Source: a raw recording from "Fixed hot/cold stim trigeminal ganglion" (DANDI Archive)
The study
Larval zebrafish are imaged by two-photon microscopy while flowing water is warmed and cooled in a fixed sequence, to study how trigeminal ganglion neurons (head somatosensation) respond to hot and cold. The description also names the lateral hypothalamus.

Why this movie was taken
It is one of several planes per fish, each with its own run; it was not chosen for what it shows. Fish 53, 6 days old, nac -/-; Elavl3-H2B:GCaMP6s, plane index 1, aimed at the trigeminal ganglion; neighbouring brain and ganglia may be in view, and no structure is labelled. Nuclear GCaMP6s brightens as calcium rises; 'vglut' in the file name may mean a second label. Single grey panel, 198 frames, 5.4 s averaged each (brief events are blurred), 0-1073 s; 0.434 µm per pixel, about 167 µm across. Fixed contrast, no motion or bleaching correction; sideways or depth shifts can mimic activity. Water: about 25 °C at start; 19 at 78 s; 25.5 at 106 s; 31 at 161-171 s; 29 at 195 s; 34 at 223 s; about 32 at 253-318 s; cooled to 19 by 414 s, held to 497 s; about 25 at 544-627 s; 32 at 659-732 s; 24 at 867 s; about 18-19 at 923-971 s; 29 at 1007-1024 s; 26 at 1052 s; 32 at 1073 s.

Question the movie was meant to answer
Does nuclear fluorescence of cells in this plane change with water temperature, and if so, which cells and when?

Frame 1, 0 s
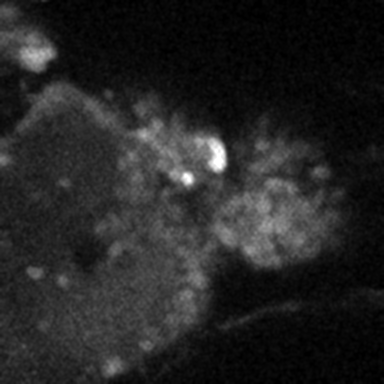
Trigeminal sensory neurons carry temperature, touch and noxious signals from the skin of the head into the hindbrain. Each sends one branch to the skin and a central branch into the brain. Heat-gated channels such as TRPV1 are likely to help set its firing, whereas zebrafish TRPA1 is reported to be needed for sensing chemicals but not temperature (Prober 2008, cited in PMC6382835), so the cold channel here is open. Firing lets calcium into the cell, and nuclear GCaMP6s reports that rise slowly, so sustained heat or cold responses should register better than single bursts. The coming warming and cooling steps test whether particular cells prefer heat, cold or the change itself.

At about 25 °C, before the first cooling, a compact cluster of packed nuclei sits beside the brain, separated from it by a dark gap. This is probably the trigeminal ganglion, though a neighbouring cranial ganglion is possible. Its cells have similar, moderate fluorescence, with none standing out strongly. The adjoining brain has nuclei along its margin and a dim, nucleus-poor interior, probably neuropil. Between brain and ganglion, a crescent-shaped group and a smaller spot are far brighter. They could be tonically active neurons, strong expressers, a second label or autofluorescent cells. One frame gives baseline brightness, not activity, so only changes tied to temperature can separate these.

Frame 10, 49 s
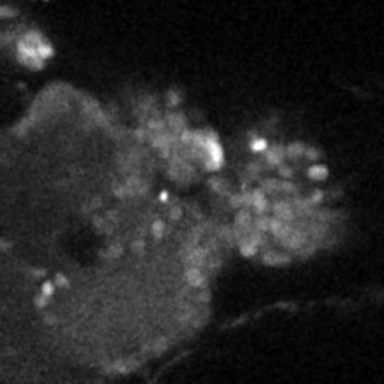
A few sensory neurons have probably begun firing as the water cools: it started to fall near 28 s and is at about 22 °C here. At the edge of the ganglion nearest the brain, one cell is raised at 44 s and among the brightest in the plane by 49 s, while its neighbours barely change. Such a rapid, isolated rise is best explained by calcium entry during firing. A cell on the outer edge, bright at 5-11 s, dims by 33 s, then brightens again from 44 s. Most ganglion cells stay at their earlier level, so any response is sparse. The timing favours falling temperature, but touch or spontaneous firing could also cause it, and the outer cell's first bright spell came before any real cooling.

Deep in the brain, a small cell group brightens from about 33 s, through activity or slow depth drift.

The 0 s frame is a poor baseline: the plane shifted before 11 s, replacing the small bright spot. The crescent's steadiness since then favours label or autofluorescence over bursting.

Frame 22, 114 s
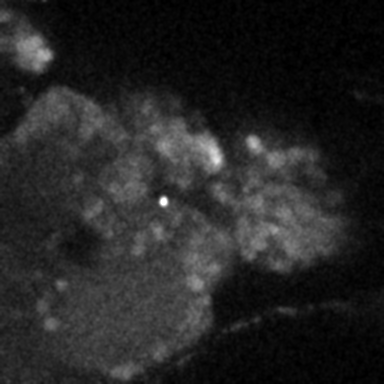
A small set of sensory neurons along the ganglion rim farthest from the main packed mass probably responds to cooling, then mostly falls quiet as the water rewarms. The cell nearest the brain stays bright, and a neighbour pressed against it brightens by 60-71 s. The outer-edge cell stays high, and one or two rim cells between them rise by 71 s. Most dim by 82-93 s, just after the 19 °C minimum at 78 s, while the main mass barely changes. The neighbour is the exception: it weakens but is still clearly raised at 98-114 s, after the water has returned to about 25 °C, so it either clears calcium slowly or keeps firing. Signal already high before the coldest point suggests sensitivity to falling temperature as well as cold itself, probably through cold-gated channels, but one cycle cannot exclude touch or spontaneous firing.

Depth shifts probably swap the small bright spots near the crescent around 82-93 s. By 103 s the earlier spot is back but most rim cells remain dim, favouring a real calcium fall. By 114 s, altered nuclei and a fainter crescent suggest another plane shift, so late changes, including those deep in the brain, are unreliable.

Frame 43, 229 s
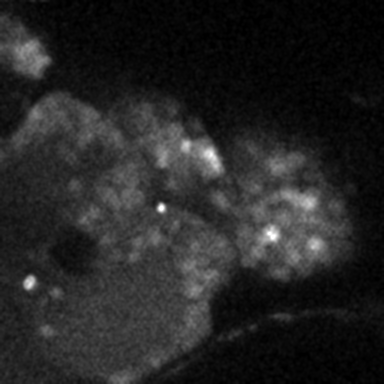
Warming makes a set of sensory neurons in the main packed mass fire in brief, shared bursts. Several nuclei in its outer part, with many fainter neighbours, brighten together at 152 s (about 29 °C), more weakly at 207 s (32 °C), and most strongly at 229 s, just after the 34 °C peak. The first burst is over within a frame or two, and the brain neuropil stays level throughout, so this is not a general brightness change. Discrete bursts in smoothly warming water suggest a trigger on top of heat-gated channels, perhaps struggling that excites touch neurons; 31.5 °C is mildly aversive to larvae (PMC12633415). A small depth shift accompanies some of them.

A central nucleus behaves differently, rising over several frames at 163-174 s (31 °C) and again from 217 s, which is nearer a graded heat response.

The two touching rim cells nearest the brain flash at 120 s, as the water slips from 25.5 toward 24.5 °C, and are dim by 131 s. At 147 s the section closely matches that at 49 s, yet at 27 °C they stay dark, so their earlier cold signal was calcium rather than depth. A brain nucleus beside the neuropil brightens from 217 s.

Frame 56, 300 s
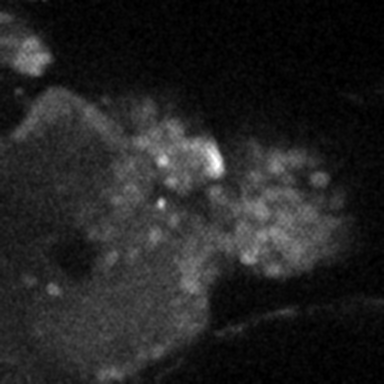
The heat-associated neurons fall quiet within seconds of the 34 °C peak, then fire together again while the water is still above 32 °C. The outer main-mass nuclei are back near their neighbours' level at 234 s, brighten together at 245-251 s along with a nucleus about 10 µm from the central cell, toward the brain, and flash more weakly at 278 and 294 s. Each time they dim again within a frame, while the surrounding anatomy at 251 and 256 s is nearly the same, so brief calcium bursts explain this better than depth. Their weakening could reflect adaptation, rarer struggling, or the slight cooling toward 32 °C.

The central cell declines more slowly, still bright at 240 s and near baseline by 251 s, and the brain nucleus beside the neuropil fades by 256 s. These falls fit calcium clearing or adaptation.

From 261 s the surrounding nuclei and the crescent differ, but the view from 278 s is stable. Between flashes ganglion fluorescence stays even at 32 °C, giving no sign of a widespread sustained warm response. One outer-rim cell becomes more distinct by 289-300 s, too slightly to separate activity from drift.

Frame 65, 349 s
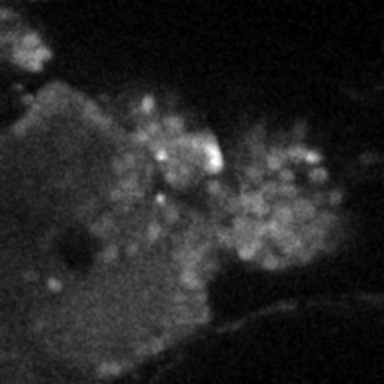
A small number of sensory neurons on the ganglion's outer rim have probably begun responding to cooling, well before the water reaches 19 °C. Two adjoining cells there brighten at 338 s, about 20 s after the 32 °C plateau ends, and by 349 s, at about 28 °C, the outermost is the brightest ganglion cell. A cell in the same place also rose during the first cooling. This strengthens the idea that falling temperature itself drives this region, since the water is still warm. The rim cell just below them stays steady. New faint nuclei beyond the rim by 349 s show a slight plane shift that could add to the rise.

The heat-associated set in the main mass flashes together twice more, at 316 s (32 °C) and 332 s (30.5 °C). At 332 s the nucleus toward the brain flares most, and all are dim again by 338 s. The anatomy barely changes around these frames, so they look like brief shared bursts, and they carry on into the start of cooling.

One cell at the outer edge of the group that holds the crescent, outside the brain, brightens by 305 s, before cooling, and stays raised, so cooling did not start it.

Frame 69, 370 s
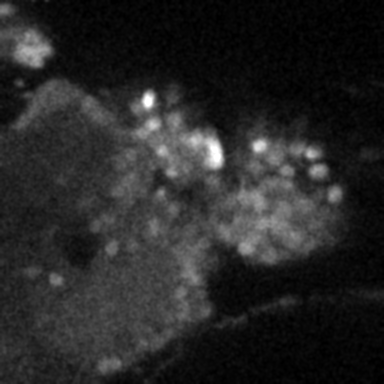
Cooling is probably recruiting more sensory neurons along the ganglion's rim, one after another. The rim cell nearest the brain is barely visible until 354 s, rises at 359 s, at about 26 °C, and is the brightest ganglion cell by 365 s. A cell in this position was also bright during the first cooling and dim through the heating, so its return strengthens the case for a cold response over touch or chance firing. The outermost cell stays raised, and the one just below it, steady until now, brightens by 365-370 s together with another farther down the rim. Staggered onsets suggest different cold thresholds, though skin location or different calcium kinetics could also stagger them.

Most of the main mass stays unchanged, and its brief shared flashes have stopped as the water leaves the warm range, arguing against a general temperature effect on GCaMP6s. Small spots near the crescent fade and other nuclei sharpen, so slow depth drift may contribute to the smaller rises.

The cell at the edge of the crescent's group, raised since 305 s, brightens further from 359 s. It lies outside the brain, so it may be another cold-sensitive ganglion neuron, but one coincidence cannot show that.

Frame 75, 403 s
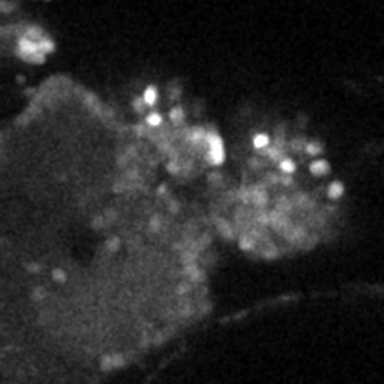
The cold-associated group of sensory neurons is probably still gaining members as cooling continues toward 19 °C. The rim cell nearest the brain brightens further through 381-387 s and then stays high. A cell between the rim and the main mass, only moderate at 370 s, climbs from about 381 s and is among the brightest in the ganglion by 398-403 s. Its later onset, while the rest of the main mass stays even, supports staggered cold thresholds. Further accumulation of nuclear calcium during sustained firing could explain the first cell's continued climb.

The outer-rim cell that led at 349 s dips briefly near 392 s but stays raised, while the two below it are now brighter.

The response is not confined to this ganglion. In the group that holds the crescent, outside the brain, the cell raised since 305 s is now among the brightest in the plane, and a second below it brightens strongly by 381 s. These could be trigeminal neurons lying apart or members of a neighbouring cranial ganglion.

Small spots between brain and ganglion also fade or brighten, so depth drift continues, but it explains such strong, lasting rises less easily. The coming hold at 19 °C should separate responses to cooling from responses to cold.

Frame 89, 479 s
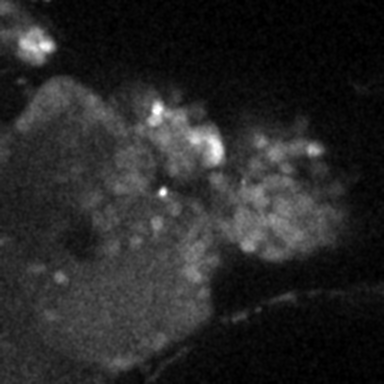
Most of the cold-associated sensory neurons lose their signal while the water stays at 19 °C, so they are probably driven mainly by falling temperature or adapt to steady cold. The two lower outer-rim cells fade first, from about 414 and 425 s, just as cooling ends. The rim cell nearest the brain holds until about 441 s, then drops and is dim by 457 s. A cell wedged between it and the late responder rises from 414 s and is prominent at 441-452 s, but is also much dimmer by 468 s. In the crescent's group the brightest cell falls over the same 447-458 s. Channel desensitisation or falling excitability could produce this, with calcium clearing as firing slows.

The outer-rim cell that led the response now outlasts the others and is the brightest in the ganglion at 479 s, so it may signal sustained cold.

Small spots near the crescent change by 452 s, and a compact spot sharpens in the gap, so depth drift contributes. Dim nuclei remain where several responders were, which favours a real calcium fall but does not prove it.

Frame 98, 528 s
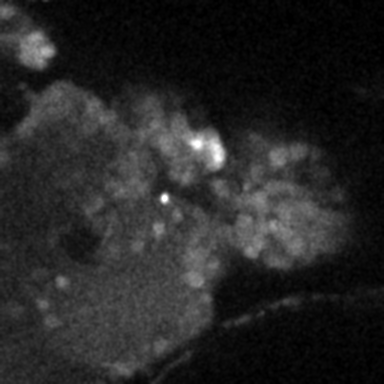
The outer-rim sensory neuron that outlasted the others has probably been firing for as long as the water stayed cold, and falls quiet once rewarming begins. Its nucleus holds its signal through 501 s, just after the 19 °C hold ends, weakens by 512 s and is barely distinct by 523 s, while two neighbours along the rim remain visible. This supports the sustained-cold role suggested earlier: its cold-gated drive may adapt little, then shut off with warming as calcium clears over seconds.

The tissue also shifts by about 2 µm, and a spot beside the crescent brightens from 512 s and is sharp by 517 s, so the final loss may partly be a change of depth. The weakening at 512 s precedes most of that change, favouring a real fall.

No group in the main mass turns on with rewarming toward 25 °C, consistent with heat-responsive cells needing higher temperatures. One cell there, facing the brain, brightens at 485-490 and again at 507 s, too briefly to link to temperature.

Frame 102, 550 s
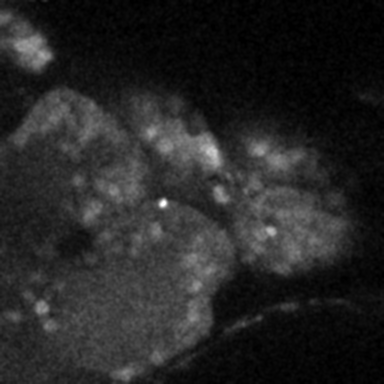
The tissue is probably drifting in depth as the water reaches about 25 °C, so this interval gives no clear evidence of a new temperature response. The small spot beside the crescent is lost by 534 s and the crescent itself dims. The brain margin becomes rounder, its gap from the ganglion opens, and different brain nuclei come into view. Changes this coordinated across separate tissues fit a new optical section better than firing.

Within the ganglion, a small central spot strengthens steadily from 534 s, and a rim cell on the side toward the crescent stands out by 545-550 s. Either could be active, but both emerge along with the new plane, as does a cell in the gap. A similar central spot was seen at 131 and 174 s, so depth alone can make this nucleus visible. It is much fainter here than at 229-234 s, however, so depth does not account for that earlier flare, which remains a candidate heat response. Most of the main mass stays even, so no widespread response to rewarming appears.

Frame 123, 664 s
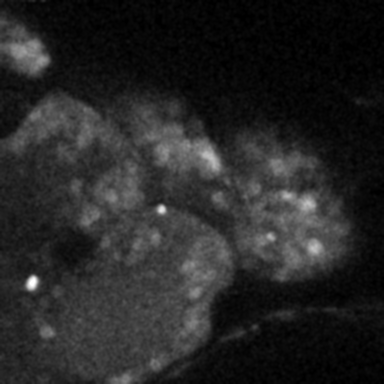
Rapid warming to 32 °C sets off the same shared bursts in a sparse set of main-mass sensory neurons. Nuclei in its outer part brighten together at 648 s, when the water is only at 30 °C, fade at 654 s, and brighten again at 659-664 s. At 561-572 s the section closely resembled that at 664 s, yet these cells were dim at 25 °C, so calcium entry explains them better than depth. They had also flashed near 29 °C at 152 s, so warm water enables this without a threshold above 31 °C. A deep brain nucleus beside the neuropil is very bright from 659 s; it may relay heat input, as one nearby brightened at 229 s.

Between 599 and 642 s, at 25-29 °C, the section returns almost exactly to that of 479-501 s, and the outer-rim cell that stayed bright through the cold is dark. Its sustained signal was therefore real cold-related calcium, not depth.

The small central spot is visible at 25 °C and no brighter yet in heat. A neighbour facing the brain flares at 566 s and fades by 588 s at steady temperature, probably spontaneous firing or touch.

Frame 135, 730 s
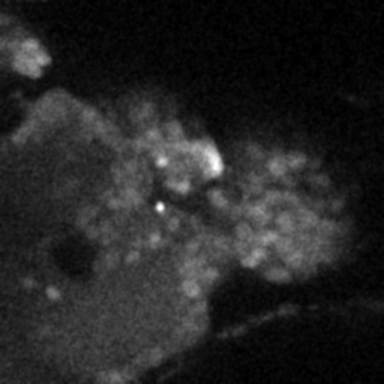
The heat-associated sensory neurons keep bursting together through the 32 °C plateau rather than staying on. The outer main-mass nuclei fade after 664 s, brighten again at 686 s, flash more weakly at 697 s and again at 713 s, and are near baseline by 719-730 s. Depth shifts around 670-675 s, when the ganglion blurs, but the anatomy at 708, 713 and 719 s is nearly constant, so the cells really do start and stop together. Brief bursts at constant temperature point to a discrete trigger, perhaps struggling in aversive warmth or synchronised nociceptor firing, rather than heat drive alone.

The small central cell follows a slower course, rising at 692 s, peaking at 697 s with a neighbour toward the brain, and fading by 708 s. It also flared for several frames near 34 °C, so a heat-related response is more likely than autofluorescence. The deep brain nucleus dims from 686 s and is weak by 719 s, perhaps through adaptation, although the plane also changes.

From 708 s the crescent brightens, new spots appear beside it and the brain margin changes, but the 713 s burst is seen in this new view.

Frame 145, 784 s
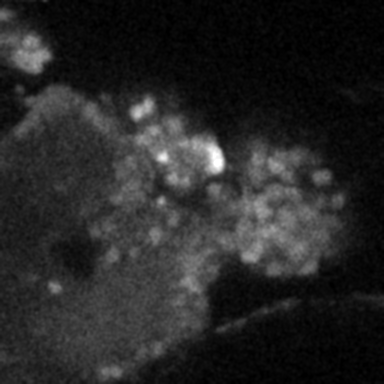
The warm-water bursts die out and rim neurons return as the water cools from 32 °C. At 735 s, still near 32 °C, the outer main-mass nuclei, the one toward the brain and a cell in the crescent's group flash together while the brain and plane stay nearly unchanged. All are dim by 741 s. A weak flash follows at 757 s (about 30.5 °C) and none after it. Their decline can therefore be timed: the bursts stop once the water leaves the warm range, as in the previous cooling.

One rim cell is faint through 757 s, emerges at 768 s and is distinct by 773-784 s, with a second just below it, while most of the main mass stays even. Cells in these positions also brightened during the previous cooling. The water is still near 28 °C, so falling temperature, rather than absolute cold, again seems the likely trigger. The onset is later than the roughly 20 s seen after the previous plateau, possibly because this cooling is slower.

A bright pair of nuclei emerges at the top of the crescent's group at 773 s. Both places also lit in the previous cooling, so cold input is plausible, but the tissue moves about 2 µm and the gap spot fades, so a new section could contribute.

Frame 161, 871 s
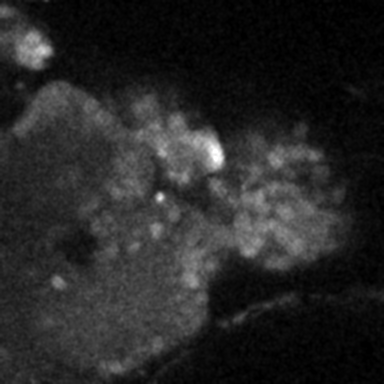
The outer-rim sensory neurons probably signal the rate of cooling, because they fade as it slows. The water falls quickly to 25.6 °C by 806 s, then only about 1 °C more by 867 s. The lower of the two rim cells distinct at 784 s peaks at 790-801 s and is faint by about 828 s; its neighbour peaks at 817 s and is dim by 839 s. The bright pair at the top of the crescent's group peaks at about 800-817 s and fades through 871 s. A phasic response, driven by falling temperature and adapting once the fall is slight, would produce this order.

Depth could also contribute, because the compact spot in the gap returns and sharpens over the same interval, reversing the exchange seen when the rim cells appeared.

The upper rim cell, the one that lasted through the 19 °C hold, instead rises gradually from about 806 s and stays distinct through 871 s, at about 24 °C. That fits a neuron following cool temperature itself rather than its rate of change, although the same drift could have helped bring it into view. The main mass stays fairly even, so no widespread response to cooling appears.

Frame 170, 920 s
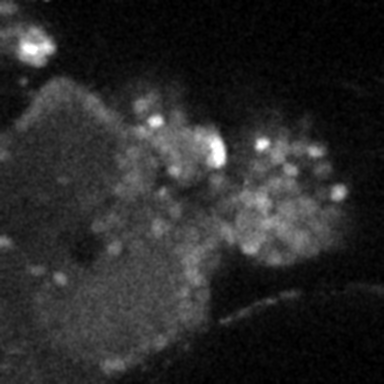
The ganglion's rim sensory neurons are probably responding to cold again as the water falls from about 24 toward 19 °C, and in much the same order as before. The upper rim cell, which led the previous 19 °C cooling and outlasted its hold, is already raised and brightens by 882 s. The rim cell nearest the brain appears abruptly at 893 s, dips at 904 s, then becomes one of the brightest ganglion cells by 920 s. A cell lower on the rim, now the outermost in view, is faint at 893 s and climbs from 904 s, and a smaller cell just inside the rim emerges by 915 s. The sequence repeats although the water starts about 8 °C cooler, so the order may come from adaptation and cooling history as well as fixed thresholds. The main mass stays mostly even, without shared flashes.

In the crescent's group, a cell on its brain side rises from 882-888 s and stays bright; the same position lit during the cooling near 381 s, which strengthens a cold role. Two deep brain cells emerge by 904 s and could receive cold input, but the fading gap spot shows that depth is still shifting.

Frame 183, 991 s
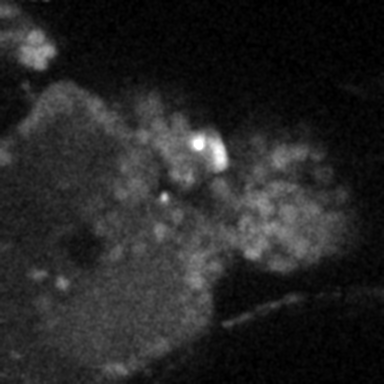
The rim sensory neurons again fade unevenly during steady cold, but a different cell lasts longest. The cell nearest the brain is bright at 931 s but nearly lost by 942-947 s, as the water settles at 18-19 °C. The upper rim cell, which stayed bright through the whole previous hold, now fades by 947 s, as does the smaller cell inside the rim by about 959 s. A cell lower on the rim, which had faded early in the previous hold, instead stays bright to 970 s, weakens by 980 s as rewarming begins, and is only a dim nucleus by 991 s. Phasic fading of most cells is therefore repeated, and something on the rim follows sustained cold each time, but no single neuron is shown to do so twice. Thermal history, adaptation or depth could decide which one lasts.

The gap spot sharpens from 942 s, so drift may contribute to the earlier fades. A spot beside the crescent brightens at 975-980 s, just as rewarming starts; one in this place also sharpened at 512-517 s, at the end of the previous hold. Either a cell responding to rewarming or a repeated change of depth could explain it.

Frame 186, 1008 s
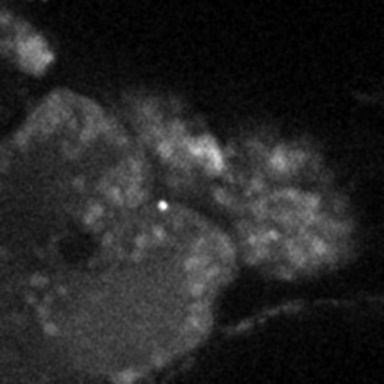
The tissue is probably moving in depth as the water warms from about 19 to 29 °C, so no new response can be assigned confidently. The brain margin rounds out and its gap from the ganglion opens, mostly between 1002 and 1008 s, while the spot beside the crescent is lost and the crescent dims. Much the same sequence followed the previous 19 °C hold, at 534-550 s, and the tissue also slides about 3.5 µm sideways between 980 and 1008 s. Throughout the recording this sideways position has followed water temperature closely, so the movement probably comes from heating and cooling of the mount or fish. Repeated rim responses could in principle repeat with the plane, but very similar sections seen at other temperatures, such as 599-642 s against 479-501 s, showed a cold-bright rim cell dark, so the plane alone does not explain them.

Within the ganglion, the small central cell sharpens from 997 s, and by 1008 s a rim cell toward the crescent and outer main-mass cells stand out. The first two also appeared with the earlier shift, favouring depth. The outer cells lie where bursts were seen in warm water, but their onset coincides with the new plane. The persistent deep brain cell fades, equally uncertainly.

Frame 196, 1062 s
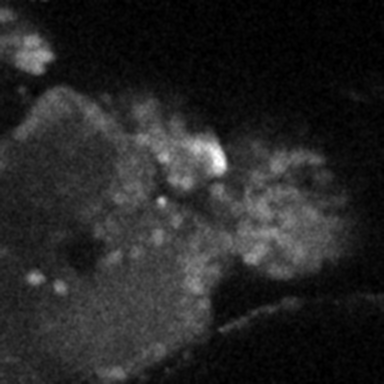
Warming to 29 °C sets off a brief shared burst in the main-mass sensory neurons. At 1013 s three outer nuclei become the brightest cells in the ganglion, with many fainter neighbours, and all are dim again by 1019 s while the neuropil is unchanged. These are the places that burst at 229, 664 and 686 s, so the same set is probably active. The plane is shifting too, but the later sections, still at 29 °C, do not show the cells bright. A temperature below 30 °C is again enough. The rim cell toward the crescent brightens at the same moment but fades more slowly, by 1035 s, as brief warmth-related firing would.

One deep brain cell beside the neuropil is absent at 1024 s, emerges at 1029 s and is very bright by 1035 s, in a closely matching view, then stays bright to 1051 s as the water cools toward 26 °C. Calcium entry explains this better than depth. Cells here also lit at 34 and 32 °C; its late onset argues against a simple heat relay.

The tissue slides back during the 29 to 26 °C cooling and turns again around 1057 s, a few seconds after rewarming begins, so its position does follow temperature. By 1062 s this brightens the crescent and closes the brain-ganglion gap.

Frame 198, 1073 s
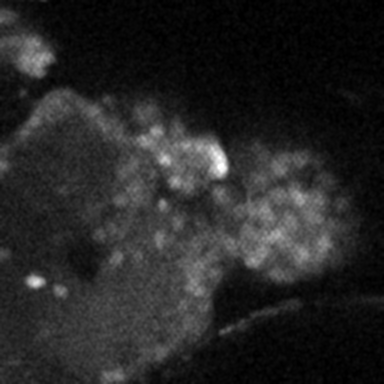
Rapid warming to 32 °C is probably setting off another shared burst in the main-mass sensory neurons, although a depth shift accompanies it. In the outer main mass, three nuclei are nearly level with their neighbours until 1068 s and distinct by 1073 s. They lie where cells burst at 229, 664, 686 and 1013 s, always in water of 29 °C or more, so a heat-enabled burst is the likelier reading. It is weaker than those, and the whole ganglion sharpens, the gap spot fades and the tissue moves 1-2 µm, so a new optical section could contribute.

One deep brain cell brightens strongly by 1073 s while its neighbour, about 11 µm away, stays nearly level. That contrast favours calcium entry, possibly from heat input. The nucleus looks wider than the one bright at 1035-1051 s, so it may be a different cell in a different section.

The recording ends before these responses can peak or fade. Overall, sparse cold responses at the rim and brief warm-water bursts in the main mass are both well supported, because closely matching sections differ with temperature. What triggers each burst, and which rim cell signals sustained cold, remain open.

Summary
Trigeminal sensory neurons carry skin temperature into the hindbrain, and nuclear GCaMP6s reports the calcium that enters as they fire. Here, most cells in the probable ganglion stayed fairly even, and two sets changed. Rim cells brightened around the first cooling (49-76 s), one after another in the second (338-452 s), briefly in the slow cooling (768-839 s) and again toward the third 19 °C step (882-931 s). Most faded once cooling slowed or the cold was held, but one rim cell stayed bright to about 501 s and a different one to about 970 s. Main-mass cells instead flashed together in brief bursts, usually one frame long, only in water near 29 °C or warmer: 15 times between 152 and 1013 s, strongest at 229, 686, 713, 735 and 1013 s. Cells in the crescent's group, outside the brain, also rose with cooling, and brain cells beside the neuropil brightened in several warm spells and at 1029-1051 s. The tissue slid by up to about 7 µm with water temperature and shifted in depth, so some slower changes are optical.

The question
Yes, for a minority of cells. For cold, the best evidence is that nearly the same section at other temperatures lacks the signal: the rim cell nearest the brain was bright at 49 s but dark at 147 s (27 °C), and the lasting rim cell was bright at 479-501 s but dark at 599-642 s (25-29 °C). For warmth, shared bursts appear and vanish within a frame or two while the brain neuropil stays level, and none occurs below about 28 °C. Similar bursts, confined wholly or mostly to warm water, appear in other planes of this fish and in two other fish recorded the same way. Whether heat drives them directly or through struggling and touch is not shown. Depth shifts still blur slow changes, such as the fades during holds, and single cells cannot always be followed.

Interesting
1. Main-mass neurons burst together at irregular moments in steadily warm water. This could be struggling that excites touch neurons, or synchronised nociceptor firing. Confidence that the bursts are real is high, and in their cause low. Recording tail movement, and repeating the steps in paralysed fish, would separate these.

2. Rim cells mostly follow falling temperature: they fade when cooling slows at 806 s and when cold is held. The cell that outlasts the hold differs between holds, so fixed phasic and sustained types are not established. Confidence in phasic signalling is moderate. Fast volumetric imaging with varied cooling rates and hold lengths would test it.

3. Probable cold cells lie at the rim and in the crescent's group, warm-burst cells in the main mass. This could reflect subtype, birth order, the skin area served or more than one ganglion. Confidence is moderate for this fish. Registered maps across fish, followed by in situ hybridisation for trpv1 and candidate cold channels in the same cells, could test it.

